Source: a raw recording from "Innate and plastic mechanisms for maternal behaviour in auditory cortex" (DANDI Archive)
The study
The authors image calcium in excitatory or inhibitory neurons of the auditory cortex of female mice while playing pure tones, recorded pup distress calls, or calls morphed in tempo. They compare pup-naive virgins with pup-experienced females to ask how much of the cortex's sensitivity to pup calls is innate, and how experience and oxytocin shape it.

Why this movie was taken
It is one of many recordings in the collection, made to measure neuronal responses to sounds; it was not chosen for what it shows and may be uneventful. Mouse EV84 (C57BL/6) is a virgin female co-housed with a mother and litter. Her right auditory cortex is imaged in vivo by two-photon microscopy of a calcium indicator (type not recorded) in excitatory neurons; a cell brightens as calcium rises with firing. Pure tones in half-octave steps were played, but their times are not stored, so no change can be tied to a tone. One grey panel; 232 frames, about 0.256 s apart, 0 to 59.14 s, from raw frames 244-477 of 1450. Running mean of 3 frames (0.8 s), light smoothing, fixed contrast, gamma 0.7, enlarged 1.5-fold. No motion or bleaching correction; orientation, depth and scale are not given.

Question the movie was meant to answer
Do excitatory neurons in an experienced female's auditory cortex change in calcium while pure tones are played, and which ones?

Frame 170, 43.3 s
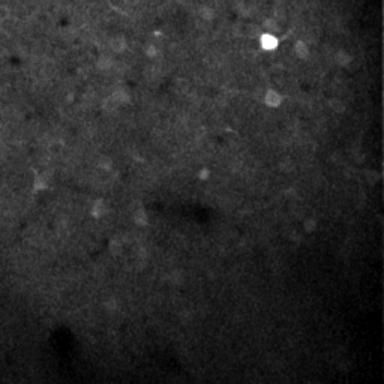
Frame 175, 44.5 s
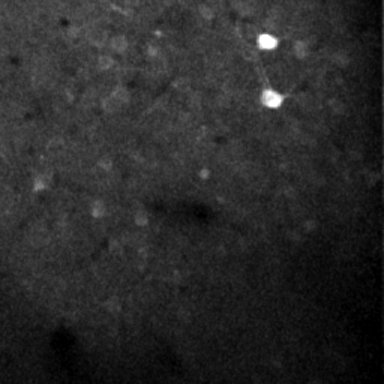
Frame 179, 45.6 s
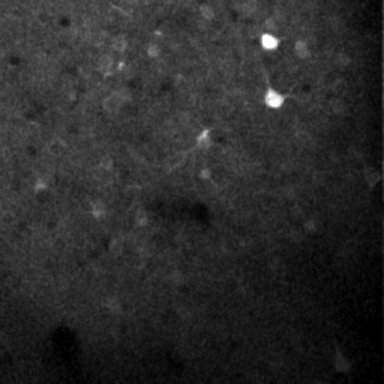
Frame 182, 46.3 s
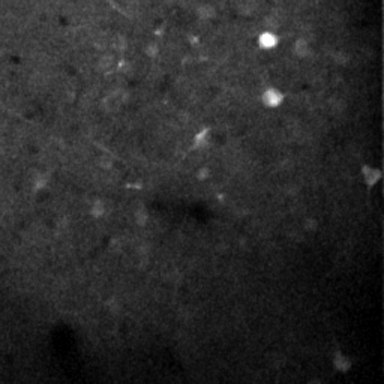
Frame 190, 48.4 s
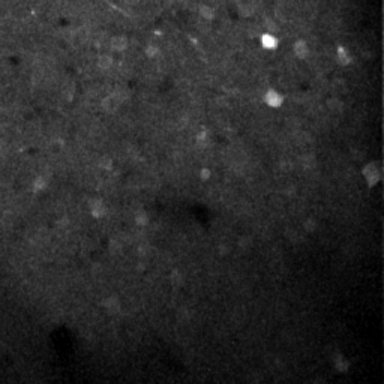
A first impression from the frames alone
Soma is a hollow ring while calcium rises but looks filled at similar brightness while it falls. In the frames, this soma has a clear dark nucleus at 43.3 s and still at 43.8 s. It fills by 44.5-46.3 s and then stays a uniform disc through 59.1 s, even when it has dimmed to a level broadly comparable with the early ring. It also looked filled while decaying in the first 3 s. Saturation or cytoplasmic glare could hide the nucleus at the peak, but not easily during the dim tail. Established: calcium in neuronal nuclei can rise later and clear more slowly than in cytoplasm. Inference: some indicator is in the nucleus and reports a delayed, long-lived nuclear calcium signal. That could also account for the slow tail earlier put down to extra spikes or buffering. A small focus change is the main alternative.

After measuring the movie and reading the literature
Cell centres stay lit after edges fade
In 34 of 38 soma-shaped calcium events from the hearing cortex of three mice, the centre of the cell, probably its nucleus, was brighter relative to the edge while the glow faded than while it rose.

The tests that would identify the centre as the nucleus and give the cause (nuclear marker, calcium-independent colour, image stack, unaveraged frames) cannot be run on these files. What follows is therefore a confirmed pattern with an inferred cause.

A neuron in the auditory cortex of mouse EV84 lights up near 43 s as a ring, then becomes a filled disc. In linearised, registered data the centre is about 0.73 times the rim on the rise and well above it on the fall. At equal rim brightness the values are 0.73 and 1.62. Clipping is confined to frames 173-181, so it cannot explain the dim tail. The dendrites fade while the centre is still bright.

Across five movies of three mice, 34 of 38 soma-shaped events have a higher centre/rim ratio on the fall (median 1.69 against 1.21); about 32 of 36 when two repeated positions are counted once. Four go the other way. Among 42 elongated events, mostly neurites, 20 increase and the median does not change. That control is thinner and dimmer, so it is supportive rather than decisive.

Some results go against the simple story. Neighbouring texture dips at frames 175-186, just as the ring fills, and the rim rebounds by frame 187, so the rim's very fast fall (tau 1.25 s) may include movement. Between frames 184 and 206 centre and rim fade almost alike, although before and after the centre is slower. A second event at 53 s lowers the ratio to 1.06, but centre and rim gain about equally, and the rim does not lead.

Processing is unlikely to have made the pattern. A centred 3- or 5-frame mean mixes rise and fall and should weaken the difference, but it leaves the one-frame lag in the rise unreliable. The clip starts mid-decay, so the earlier event's rise is unseen. One optical plane with no stack leaves brief focus changes unresolved.

The best explanation, about 80% likely, is indicator in the nucleus reporting a delayed, slower-clearing calcium signal. Indicator kinetics, buffering or movement of indicator are not separated. It does not explain the whole slow tail, because the late rim also falls over several seconds.

This is known biology. The jGCaMP8 paper states that nuclear calcium signals are slower, and nucleus-filled cortical neurons have wider transients in vivo. Eder and Bading saw no such lag with slow uncaging. Only these particular cells and counts are new. The source paper could not be opened; its record does not mention the effect. The practical point is that whole-soma traces from these cells may mix two time courses.

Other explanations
1. Focus or tissue movement (about 7%). For: the texture dip at frames 175-186 and the rim rebound coincide with filling. Against: neighbour texture recovers to about 0.75-0.9 in most regions after frame 187 (one region 0.59 at frames 211-216) while the disc persists; shifts stay under 0.2 px; a chance movement should not favour the fall in 34 of 38 events.
2. Mask, blur or background bias (about 5%). For: masks were drawn from rise-to-decay averages, brightness matching was loose in several cells (for example 1,572 against 2,253), and the elongated control is thinner and dimmer, so less sensitive to a hole. Against: the same masks serve rise and fall, and the control shows no shift.
3. Clipping or glare (about 1%). The tail is far below clipping.
4. Overlapping second cell (about 3%). A dim neighbour touches the soma on the left; the filled area is centred in the ring.
5. Calcium-driven entry of indicator into the nucleus (about 4%). Not testable without a reference colour.

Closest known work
PMC10060165 (jGCaMP8; opened, passages read): nearest. States that nuclear Ca2+ signals are slower and that excluding a sensor from the nucleus makes it look faster, citing Bengtson and Bading 2012. Same principle; the passages give no centre and rim time courses within a soma. Left as new: only these particular cells and the counts.
PMC9699699 (GCaMP-X; opened, passages read): nucleus-filled cortical neurons in vivo have wider transients and slower on/off rates. Differs by comparing cells, attributed to indicator damage.
PMC1950097 (Eder and Bading 2007; opened, passages read): cytosolic rises drive nuclear transients in hippocampal neurons, but no measurable delay or decay difference. This speaks against a universal lag; it used uncaging and signals lasting many seconds.
PMC5904127 (opened): nuclear GCaMP accumulation and nuclear sensors. PMC3403568 (opened): nuclear shape alters nuclear calcium dynamics. PMC2262942 (opened): nothing relevant found.

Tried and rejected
- My first draft used the second event (frames 208-212) as a repeat of the ring and as proof against focus change. Rechecking the a check values shows that centre and rim gain about equally from frame 207, so that support and the idea that ring shape marks fresh activity were dropped.
- Fixed-circle survey mixed neurites with somata; some sites went the other way, e.g. 15980626 (138,109) 2.27 to 1.00.
- Onset-drawn masks failed on incomplete rings (15980624 at 132,90; 15980626 at 100,116). Some cells changed little at first, e.g. 15980492 (318,86) 1.05 to 1.06 at frame 146, and 15980502 (296,134) 1.19 to 1.22 early in the fall.
- Opposite cases in a check: main (137,202) 1.79 to 1.71 and (191,289) 1.99 to 1.94; 15980502 (290,177) 0.95 to 0.72 and (300,157) 1.90 to 1.32.
- 14 of 15 events with a low rise ratio increased by more than 0.1, but they were selected on the rise ratio, so this is not used.
- Soma-shaped events were chosen by size and roundness and were not all checked by eye.
- A check sampled the wrong rows and was not used.

